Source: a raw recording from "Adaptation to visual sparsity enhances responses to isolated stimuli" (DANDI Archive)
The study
The authors image genetically targeted optic-lobe neurons in living, head-fixed flies viewing light and dark patterns, and ask whether responses depend on stimulus sparsity, that is, whether contrast changes are rare and isolated or dense. The optic lobe is built of repeating columns serving neighbouring points of the visual field, with ON (brightening) and OFF (darkening) pathways.

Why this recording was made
It is one of many covering several cell types. Here Mi1, ON-pathway medulla cells, express GCaMP6f (R19F01 driver; brighter = more calcium) in a female, 2-7 days old. Top: fluorescence. Bottom: difference from each pixel's clip median (grey none, white brighter, black dimmer). One plane, one minute starting 0.5 min into a 15 min recording; clip time 0-59.69 s, 195 frames, each averaging 4 raw frames at a stated 13 frames/s (the file also carries a conflicting rate of 3). Background subtracted, smoothed, fixed contrast; large alignment jumps undone in 287 raw frames, so remaining whole-image jumps are not neural activity. Paired black and white edges may be tissue motion; faint stripes may be stray stimulus light. Stimulus identity and times, and scale, are not recorded; orientation may be rotated or mirrored. The excerpt was not chosen for its content and may be uneventful.

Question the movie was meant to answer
Does calcium in Mi1 neurons change during visual stimulation, and if so, when, where and in which direction?

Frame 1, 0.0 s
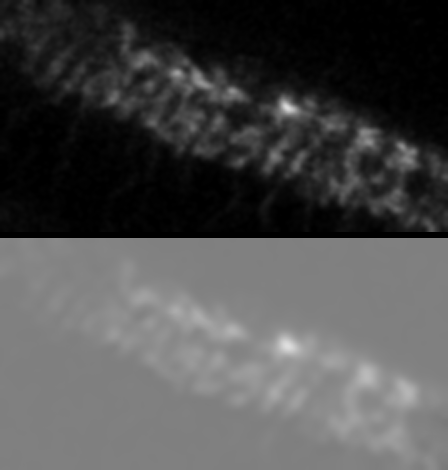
The band is a stretch of medulla neuropil in which neighbouring Mi1 neurons lie side by side, each serving one column and so one point of the visual field. In other work, photoreceptors drive L1, which releases glutamate onto Mi1 arbors. Brightening silences L1 and relieves inhibition through glutamate-gated chloride channels; GABA-gated inhibition also shapes ON responses, and Mi1 still responds when it alone lacks the glutamate channel, so L1's direct synapse is not the only route (PMC6845231). Mi1 then depolarises with graded voltage, calcium enters, and it releases acetylcholine onto the ON-motion detector T4. Mi1 arbors lie in layers M1, M5 and M9/10. Here GCaMP6f fills patches along both margins of the band, joined by slender processes, probably arbors in two layers linked by neurites, though which layers is uncertain; very faint fibres leave one side.

The experiment asks whether these neurons respond differently to rare, isolated contrast changes than to dense ones.

At this moment, Mi1 calcium stands above its one-minute median along much of the band, strongest in one compact arbor patch and in several others along the same margin, and weakest at the dimmer end. The rise has no matching dark edges, which argues against simple tissue displacement. It could be a shared visual response already under way, but one frame cannot separate that from later bleaching or a focus change, and the stimulus is unknown.

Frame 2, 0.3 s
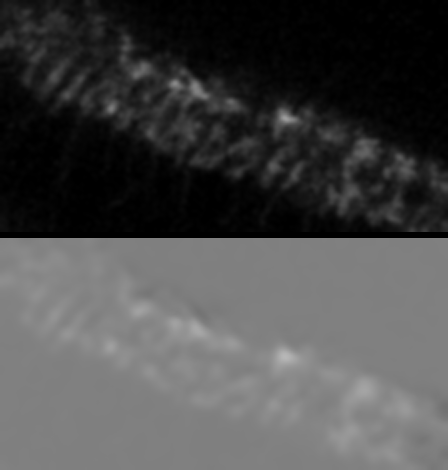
Mi1 calcium is falling from its opening level over much of the band. The tissue slips toward the axon side in the same interval, but the same arbors followed through the slip still dim: the most active patch keeps its shape and loses over a third of its GCaMP6f signal, arbors toward the far end lose up to about as much, and those nearer the dimmer end about a fifth. A fall within 0.3 s is fast enough for calcium clearance and GCaMP6f unbinding, as might follow a brightening that has ended, with L1 inhibiting Mi1 again.

Against a single shared decline, the arbors and slender neurites at the dimmer end become 10 to 20% brighter and look crisper. That could be Mi1 cells serving other points of visual space depolarising, but thin dark edges now line the outer margin, so a small focus change during the slip probably contributes.

Most arbors still sit above their median, and the decline survives the slip, so the raised signal at the start was probably mostly calcium rather than movement.

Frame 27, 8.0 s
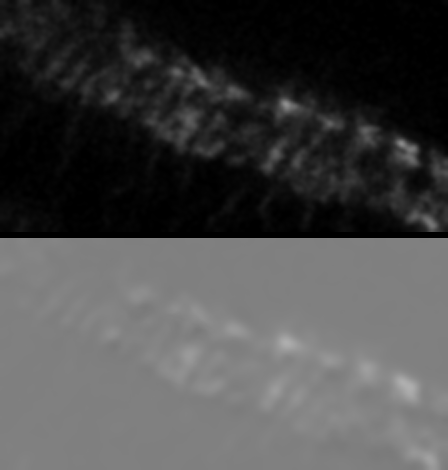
Mi1 calcium switches between broad and strictly local activity. The opening rise collapses to about the median or just below by 1.5 s, and most of the band then stays quiet, apart from a brief flare in arbors at the far edge near 1.8 s. At 4.0 s one or a few neighbouring columns light up on their own within a single 0.3 s step, in the arbors at both margins and the neurites joining them, reaching about three to four times their resting signal. They hold until about 5.8 s and are still fading at 7.1 s, while adjacent columns barely change.

This column-shaped response is hard to explain by movement, and suits Mi1 cells depolarised by brightening at one small point of visual space. A faint fibre leaving beneath them also brightens, so the two layers are probably M1 and M5, with axons running on toward M9/10.

From about 7.4 s, before that column has fully quietened, calcium begins to rise elsewhere, and by 8.0 s it is up across many columns, less at the dimmer end, as if brightening now covers more of the visual field. The tissue shifts during these steps, so their size is uncertain. The stimulus itself remains unknown.

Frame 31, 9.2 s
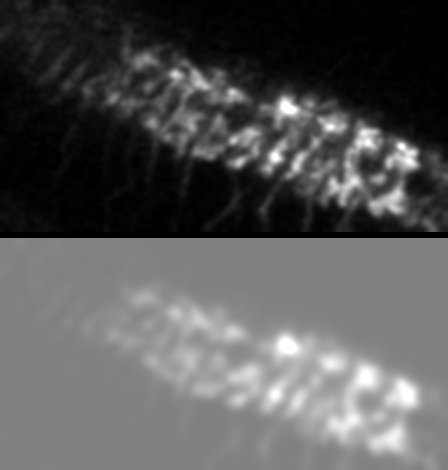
Mi1 calcium now builds into the strongest response so far, climbing step by step over 1.2 s and spanning many neighbouring columns. Arbors along the outer margin, away from the fibres, are raised first; the opposite layer catches up from about 8.6 s, although uneven GCaMP6f levels could exaggerate that lag. By 9.2 s both layers, their linking neurites and several fibres leaving the band are bright, which strengthens the reading of these fibres as Mi1 axons heading for M9/10. With almost no dark edges, movement cannot explain it.

GCaMP6f rises within about 0.1 s in other neurons, so this slow climb probably reflects calcium accumulating during prolonged or repeated brightening, or brightening that spreads across the visual field.

The response is spatially limited: the dimmer end barely gains, and arbors just past the last bright patch at the other end fade. Those columns may view points outside the brightening, though weak expression or focus could contribute at the dim end.

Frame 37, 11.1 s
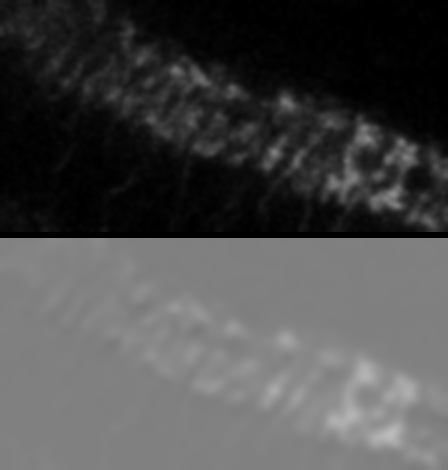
Mi1 calcium peaks, spreads into the columns that had lagged, then drains from nearly the whole band. The main columns hold their high level until about 9.8 s. Meanwhile the dimmer end brightens step by step from 9.5 s, its arbors and neurites clearest at about 10.2 s. This corrects my 9.2 s suggestion that these columns might lie outside the brightening: they respond, but later and more weakly. A bright edge or expanding light crossing visual space would recruit columns in this order, though the stimulus is unknown.

The fall is plain from 10.5 to 11.1 s in both layers and the axons, without the dark edges expected of movement; blur makes its start near 10.2 s uncertain. The brightest outer arbor loses signal early, while the large arbor cluster near the other end stays most elevated, and arbors just beyond it now sit slightly above median. Renewed L1 inhibition after the light ends, or Mi1 adapting to steady light, could both explain the decline.

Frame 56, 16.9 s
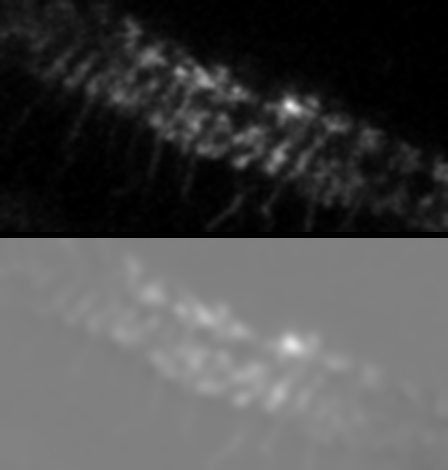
Mi1 neurons return to rest, then fire up a second broad calcium response. By 12.0 s most arbors are back near their median; the large cluster that was highest at 11.1 s keeps a small excess, gone by 12.9 s. Both layers then stay quiet, slightly below median by 15.1 to 16.0 s, as expected if L1 is again holding Mi1 inhibited and the median includes active periods.

Between 16.0 and 16.9 s calcium rises across many columns, in both layers, the linking neurites and several axons, without paired dark edges. The brightest outer arbor leads in strength, while the cluster that stayed active longest last time barely responds. Columns therefore do not simply rise and fall together, which suits brightening at a different place, or an early phase of a spreading stimulus. The dimmer end already gains modestly, so its earlier lag is not obvious here.

The strong rebound makes bleaching an unlikely cause of the earlier decline; a repeated stimulus is plausible but unproven.

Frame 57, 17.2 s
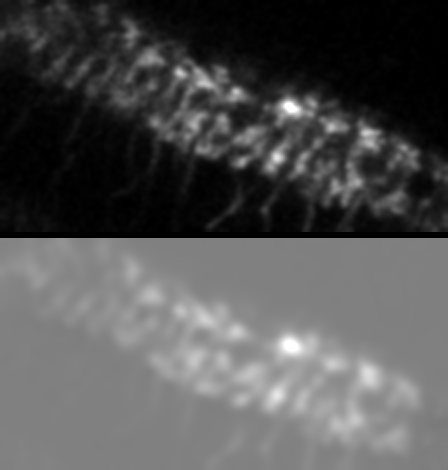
The second Mi1 response spreads within 0.3 s into the columns that had lagged at 16.9 s. The arbor cluster toward the brighter end, then barely above median, now rises strongly. In these columns the outer arbors, linking neurites, inner arbors and an axon below them brighten together, as expected if whole Mi1 cells depolarise; no lag between layers is visible. So my 16.9 s note caught this cluster before its turn rather than failing to respond.

The columns already active rise less, though the strongest outer arbor gains further. At the dimmer end, the outermost arbors gain modestly while nearby inner arbors stay level or fade. Just past the newly active cluster, arbors drop back to about median, leaving a sharp boundary.

Neighbours recruited in sequence suit a bright edge or expanding light crossing visual space, with the boundary marking its present limit. Sharper fine structure suggests a small focus change, but that alone would hardly produce such a large, regional gain without dark edges.

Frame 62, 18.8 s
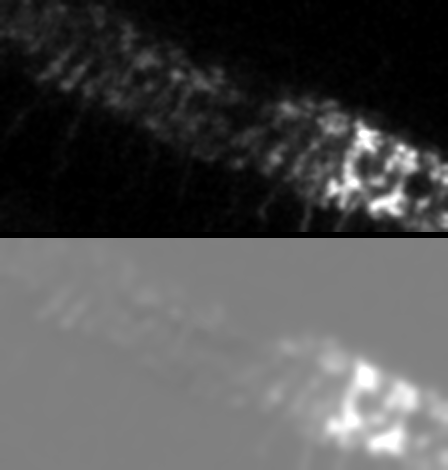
The Mi1 response moves along the medulla: calcium drains column by column from the dimmer end while the columns toward the other end climb to their highest level yet. The dimmer end fades first, by 17.8 s. The brightest outer arbor and the inner arbors below it hold until about 17.5 s, then fall together to roughly a quarter of their peak by 18.8 s. The large cluster keeps rising, filling outer arbors, neurites and inner arbors alike, and its axons stay bright while those of the quieted columns fade.

Arbors beyond the boundary I noted at 17.2 s now rise too, so it was indeed a moving front. Simultaneous opposite changes rule out bleaching and make a simple focus shift unlikely. A bright bar or edge sweeping across visual space fits, with renewed L1 inhibition or local adaptation probably ending each column's response. This cluster also outlasted its neighbours in the first response, hinting at a repeated sweep.

Neurites at the dimmer end sharpen faintly by 18.8 s, too little to call a response.

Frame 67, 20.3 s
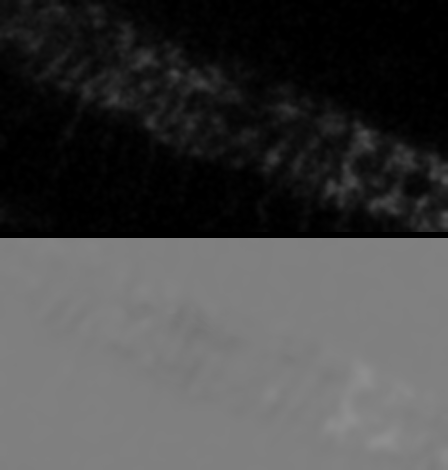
Mi1 calcium drains from the last active columns, ending the second response. The large cluster holds near its peak until 19.1 s, starts down by 19.4 s, loses roughly half its signal by 19.7 s and keeps only a small excess at 20.3 s. Its outer arbors, neurites and inner arbors fall together and its axons fade, so whole cells are probably repolarising. GCaMP6f takes a few tenths of a second to decay in other neurons, so calcium itself may have dropped faster than this.

The arbors just beyond the cluster fade nearly in step with it instead of peaking later, leaving only a slight excess at the edge of the imaged area. A sweeping bar may have passed out of view, but light ending over these columns at once fits equally well.

Columns quieted earlier sit slightly below median, perhaps held down by L1, though the median includes active periods. The faint neurite sharpening at the dimmer end also disappears, so it was not the start of a new response.

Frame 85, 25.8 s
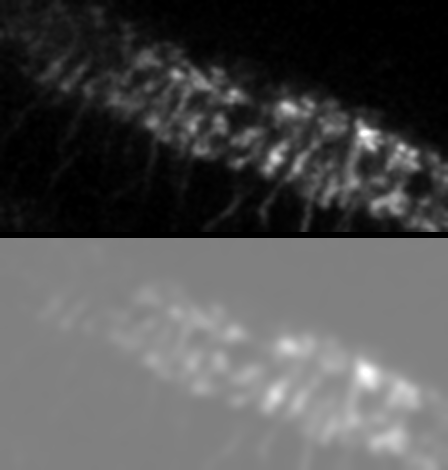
Mi1 neurons return to rest, then mount a third broad calcium response. The large cluster's leftover excess is gone by 21.2 s, and the whole band sits slightly below median to 22.2 s. Isolated columns then light up in turn. At 22.5 to 22.8 s a column beneath and beside the strongest outer arbor brightens, its inner arbors about doubling and an axon below it emerging. From 22.8 to 23.7 s another column, the one that responded alone at 4.0 s, brightens more weakly through outer arbors and neurites. The far edge flares from 23.4 to 24.0 s. Brightening at a few small points in succession would explain this, though spontaneous activity cannot be excluded.

The broad rise begins at 24.3 s in the strongest outer arbor. By 24.9 s many columns are active, and by 25.8 s both layers, their neurites and several axons climb further, without dark edges. The large cluster joins early this time and its outer arbor becomes the strongest, while the dimmer end gains modestly. Recruitment therefore does not repeat the second response's order, which weakens my idea of an identical repeated sweep. Broad responses nonetheless begin roughly 8 s apart, hinting at a regularly timed stimulus.

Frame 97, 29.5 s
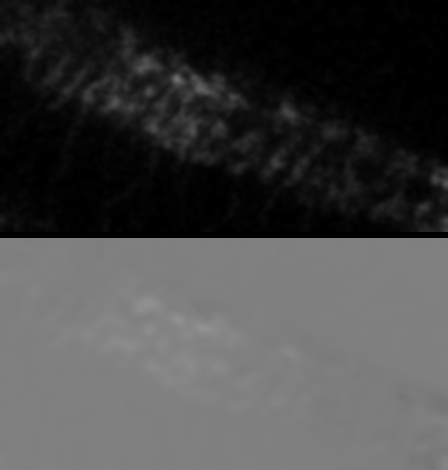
The third Mi1 response crosses the medulla in the opposite direction to the second. Calcium in the large cluster peaks near 26.5 s, filling outer arbors, neurites, inner arbors and axons, then falls by 27.7 s just as mid-band columns, including the strongest outer arbor, reach their highest level. The dimmer end peaks last, near 28.3 s, with its clearest response so far, so weak expression or focus does not explain its earlier small gains. By 28.9 s all these columns are draining, and at 29.5 s only the mid-band and dimmer columns keep a slight excess.

This reversal revives a moving stimulus, but one whose direction varies. Because most columns were already active at 25.8 s, the order lies mainly in peak and decline, so a dark edge sweeping behind a wide bright region, restoring L1 inhibition column by column, would also fit. Mi1 itself is not known to be direction selective; T4 extracts direction from such sequences.

The straight-edged patch beyond the cluster at 28.9 s is probably an alignment artefact, not a local response.

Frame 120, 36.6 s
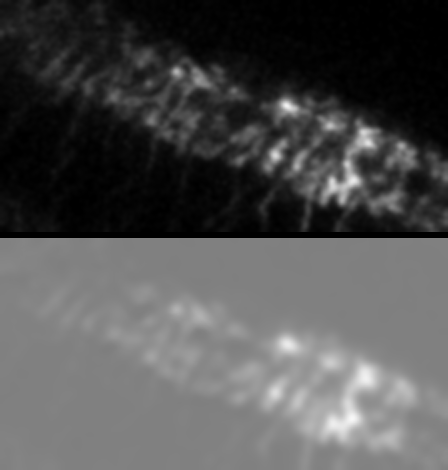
Mi1 neurons rest with isolated columns flickering, then produce a fourth broad response, this time recruited from the dimmer half of mid-band toward the large cluster. Calcium is at or slightly below median by 30.8 s in most columns. One mid-band column brightens weakly at 31.4 s. At 32.3 s, and again at 33.2 s, an outer arbor beside the cluster and the processes beneath it brighten to two or three times rest, perhaps one column answering a small bright point. Over the same interval the far-edge arbors climb strongly, from about 31.7 s to a peak near 33.8 s, and fall again as the broad response begins.

From 34.2 s the mid-band columns nearer the dimmer end rise; they level off at 35.4 s and slip slightly, while the strongest outer arbor and then the large cluster keep climbing to 36.6 s through outer arbors, neurites, inner arbors and axons. Such different time courses in nearby columns, without paired dark edges, argue against bleaching or simple movement.

This order resembles the second response and reverses the third, supporting brightening that sweeps in varying directions. The gap before onset is nearer 10 s, so the regular 8 s timing I suggested is doubtful.

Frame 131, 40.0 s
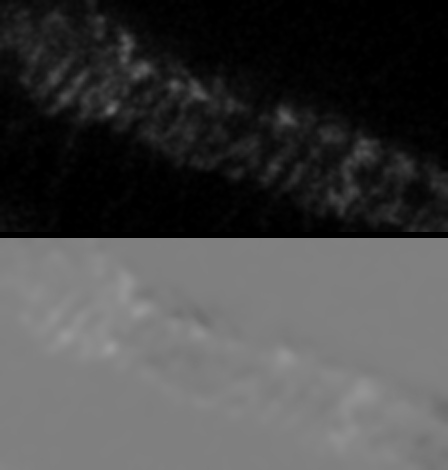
Mi1 neurons dip briefly, then mount a second, stronger surge before nearly all of them return to rest. At 37.2 s calcium slips in the strongest outer arbor and in inner arbors nearby, while the large cluster falls slightly. By 37.8 s mid-band columns and the cluster rise together through outer arbors, neurites, inner arbors and many axons, and they stay high at 38.2 s. Mid-band cells that had been declining are thus driven again, so a single sweep, as I proposed at 36.6 s, cannot explain the whole response; repeated brightening, or a sweep followed by wider light, probably can.

The dimmer end gains most at 38.8 s, while the main columns start down, resembling the first response, although a tissue or focus shift may contribute. Calcium then falls across the band by 39.4 s, and the axons fade, suggesting renewed L1 inhibition over many columns at once. At 40.0 s the dimmer end keeps a small excess, but dark edges along the outer margin indicate movement, so lasting activity there is uncertain.

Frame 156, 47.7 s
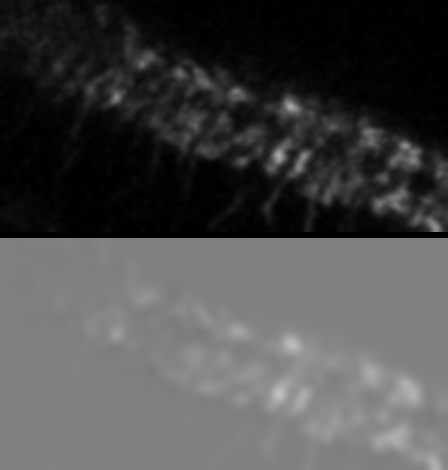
Mi1 neurons finish the fourth response, rest for several seconds with only isolated flickers, then start a fifth that rises across many columns almost together. The dimmer end's excess at 40.0 s is gone by 41.2 s while the dark outer edges persist, so it was probably largely lingering calcium rather than movement.

During the rest, an outer arbor beside the cluster brightens weakly at 43.7 s, and at 44.6 s the inner arbors of the column that responded alone at 4.0 s brighten, far less than before. Inner arbors at the far edge climb to more than three times rest by 46.2 to 46.5 s, then slip back before the rest of the band responds. Small points of brightening could explain these events, as could spontaneous activity.

By 47.4 s mid-band columns and the cluster rise together, and by 47.7 s calcium fills both layers, with several axons bright, while the dimmer end hardly gains. Because the far edge was already fading, its activity was probably another isolated event rather than the start of a sweep, and the shared onset suits brightening over a wide region. The tissue also shifts at 47.4 s, but the climb continues afterwards without matching dark edges. Starting about 13 s after the fourth, this response further weakens a fixed 8 s rhythm.

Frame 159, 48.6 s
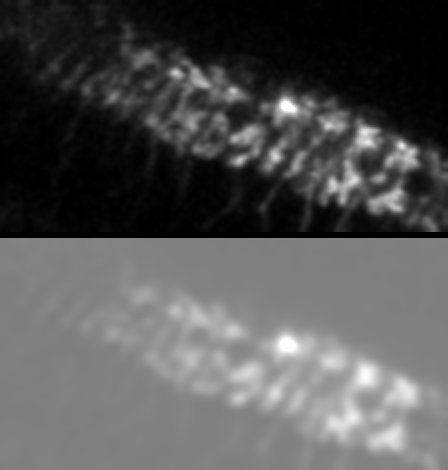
Mi1 calcium climbs steeply in both layers, making this one of the strongest moments so far, as columns already recruited are driven harder and gaps between them fill in. Step by step from 48.0 s, the large cluster's outer arbors, neurites and inner arbors brighten together, and an axon beneath it emerges. Outer arbors between the cluster and the strongest mid-band arbor, barely active at 47.7 s, join by 48.3 s. That arbor now reaches the display limit, while inner arbors near it, bright early, stay level until 48.3 s and then climb too.

The far edge takes little part, and the dimmer end gains only modestly. The cluster and mid-band columns climb side by side for more than a second, so a narrow passing bar fits poorly. A wide bright region or repeated brightening, with calcium accumulating, is likelier. A slight tissue shift cannot explain such broad gains without dark edges.

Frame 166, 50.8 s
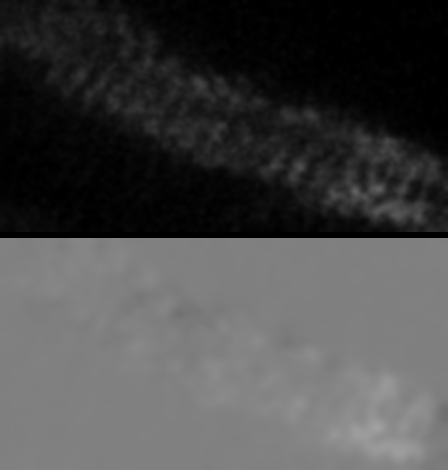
Mi1 calcium peaks, recruits the dimmer end last, then drains from the whole band, closing the fifth response. The main columns top out near 48.9 s and hold to 49.2 s, with both layers, neurites and many axons bright, while outer arbors and neurites at the dimmer end gain late, as in the first and fourth responses.

By 49.8 s mid-band cells have dropped sharply, including the strongest outer arbor, whereas the large cluster keeps much of its signal and reaches half its peak about half a second later. It is the most active region at 50.2 s and still fading at 50.5 s. The cluster rose with its neighbours yet stays active longest, so a simple passing bar or trailing dark edge fits poorly. Light ending over many columns at once, with L1 inhibition returning and calcium clearing more slowly or from a higher level in the cluster, probably fits better.

Arbors blur by 50.8 s, so movement or defocus probably exaggerates the final drop; the cluster's small excess may be lingering calcium.

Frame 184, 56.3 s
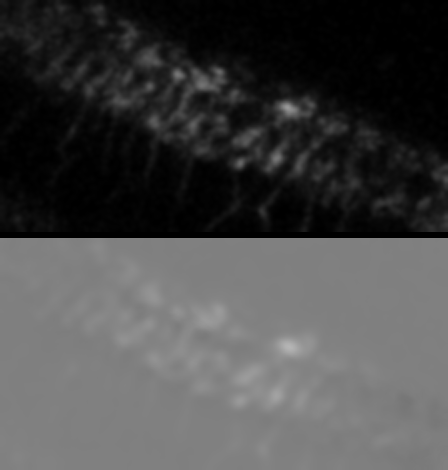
Mi1 neurons finish clearing calcium from the fifth response, rest for about 3 s, then begin a sixth. The large cluster still holds a clear excess at 51.7 s, when its arbors are sharp again, so its late signal at 50.8 s was not just blur. GCaMP6f decays faster than this in other neurons. The cluster's calcium therefore probably stayed high after its neighbours', through later input or slow clearance, which weakens my idea of light ending everywhere at once.

By 52.6 s the band is near median, and from 53.5 to 55.4 s slightly below it, as expected if L1 is again inhibiting Mi1.

Between 55.4 and 56.3 s, mid-band columns rise steeply through outer arbors, neurites and inner arbors, with several axons bright and no paired dark edges. The dimmer end gains modestly, while the large cluster and far edge stay near or slightly below median. This pattern resembles the early second and fourth responses, so brightening may again reach mid-band columns before the cluster, though its next step is not yet seen.

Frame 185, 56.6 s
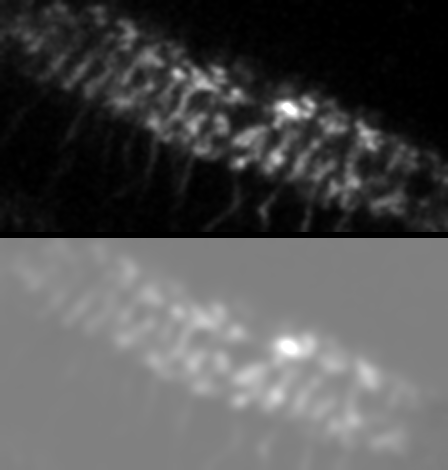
The sixth Mi1 response spreads into the large cluster within 0.3 s, the step left open at 56.3 s. There, cells that sat near or below median now brighten through outer arbors, neurites and inner arbors together, and the axons beneath them become clearer, as expected if whole Mi1 cells depolarise. Mid-band columns are driven harder too, with the strongest outer arbor reaching the display limit, and the dimmer end gains modestly.

Arbors at the far edge stay near median, leaving a sharp boundary just past the cluster. This closely repeats 17.2 s, so brightening again probably reaches mid-band columns before the cluster, perhaps as a spreading edge. However, since mid-band calcium still climbs, a wide bright region fits better than a narrow bar.

Finer detail suggests tissue has returned to focus, which may inflate the gain, but the regional pattern without paired dark edges points mainly to calcium.

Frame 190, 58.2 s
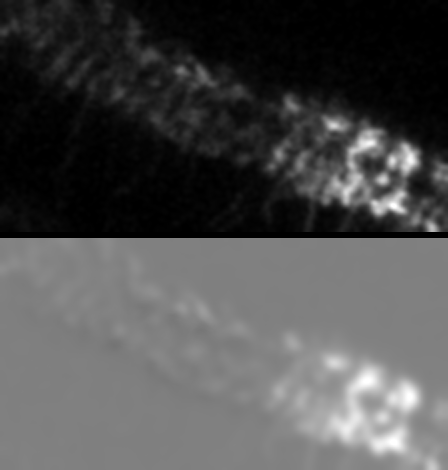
The sixth Mi1 response travels along the medulla, with calcium draining behind it while columns ahead are still being recruited. The dimmer end fades from 56.9 s and nears its median by 57.5 s; neighbouring mid-band columns follow, and the strongest outer arbor holds until about 57.2 s, then drops to a small excess by 58.2 s. Meanwhile the large cluster climbs through outer arbors, neurites and inner arbors together, and far-edge arbors, level at 56.6 s, join by 57.8 s and strengthen.

This closely repeats the second response, including its front crossing the boundary beyond the cluster. A bright bar or edge sweeping visual space fits, with L1 inhibition or local adaptation ending each column's activity after roughly 1 to 2 s. The trailing decline corrects my 56.6 s preference for a wide bright region over a bar. Tissue shifts slightly by 58.2 s, so fine changes, such as the new spot between the cluster's layers, are uncertain, but movement cannot explain opposite regional changes.

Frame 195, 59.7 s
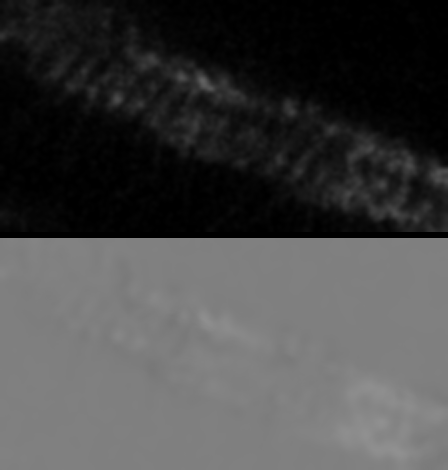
Mi1 neurons in the last active columns lose their calcium, ending the sixth response. The large cluster holds near its peak to 58.5 s and slips slightly by 58.8 s, then loses most of its excess by 59.4 s. Its outer arbors, neurites, inner arbors and axons fade together, so whole cells are probably repolarising as L1 inhibition returns or they adapt. By 59.7 s the cluster, far edge and a few mid-band outer arbors keep only a slight excess; small tissue shifts make the mid-band remnant uncertain.

Recruitment, spread and collapse match the second response in order and speed, about 39.4 s later. The first and fifth responses are separated by the same interval, as are the opening decline and the fourth's end, and column time courses over the last 20 s agree closely with those of the first 20 s (correlation 0.92). A stimulus sequence repeating about every 39.4 s explains this far better than the 8 s rhythm I first suggested. The isolated single-column events recur poorly at that interval, so they probably have another cause, either non-repeating small stimuli or spontaneous activity.

Mi1 calcium thus rises repeatedly, column by column, but its link to particular stimuli remains unrecorded.

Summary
Mi1 neurons report local brightening. In other work, light silences L1, relieving glutamatergic inhibition, with GABA-gated inhibition also contributing (PMC6845231), so Mi1 depolarises, takes in calcium and excites T4. Here side-by-side Mi1 cells, probably one per column, carry GCaMP6f in two arbor layers (probably M1 and M5), linking neurites and axons.

Calcium was raised at 0 s and near rest by 1.5 s. Six broad responses followed, at about 8-11, 17-20, 24-29, 34-40, 47-51 and 56-59 s, with near-median rest between them. In four of the rests, single columns or the far edge lit up alone, most clearly at 4.0-7.1 s and again around 22.5-24, 31-34 and 44-46.5 s. The layers, neurites and axons mostly rose and fell together, suggesting whole cells depolarised. Columns did not: the second and sixth responses travelled from mid-band into the large cluster, while the third peaked and declined in the opposite direction. The fourth surged twice; the first and fifth rose over most columns nearly together and reached the dimmer end last. Repeated recovery argues against bleaching, and opposite changes in neighbouring columns argue against movement. Sweeping, wide or repeated brightening probably explains much of this.

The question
The movie answers it partly. Mi1 calcium clearly changes, repeatedly and mainly upward from rest, in both layers and axons of many columns, by roughly ten times or more in the strongest arbors. The rises at 16.9 and 48.6 s contrast with near-rest states at 29.5 and 59.7 s, and lack the paired dark edges of movement. The place differs too: at 16.9 s mid-band columns lead while the large cluster barely responds, whereas at 48.6 s both are strong. Small dips below median do not establish a response of opposite sign, because the median includes active periods. The broad responses repeat every 39.4 s, and Mi1 cells in another fly of the same dataset follow the same cycle at the same time after recording starts, which points to a shared external stimulus. The movie still cannot show which light changes caused the responses, at what delay or with what contrast, and cannot test sparse against dense stimuli, because stimulus times and identity are missing.

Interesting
1. Columns are recruited, or peak and fade, in differing orders (17-20, 26-29 and 56-59 s). This could mean a stimulus moving in several directions, although Mi1 itself is not known to be direction selective. The orders are fairly secure, their cause is not. Mapping each column's receptive field, then showing edges of known direction, would test it.

2. The large cluster stays active roughly 0.3 to 0.6 s after its neighbours in the first and fifth responses, with a remnant still clear at 51.7 s. Later input, slower calcium clearance or weaker adaptation could explain this. I am moderately sure of the delay, less so of any cell difference, since the stimulus may simply end later there. Identical flashes on every column, with voltage imaging of Mi1 and L1, would separate these.

3. The broad responses repeat after 39.4 s (column time courses correlate at 0.92), and the second fly matches the cycle to within about 0.3 s (correlation 0.82 over its last 40 s). A repeating stimulus sequence is therefore likely, although only one and a half cycles are seen here. The isolated column events recur poorly, so they may be spontaneous or driven by something outside that cycle. Autocorrelation of the full 15 min, a photodiode record and darkness controls would test both.

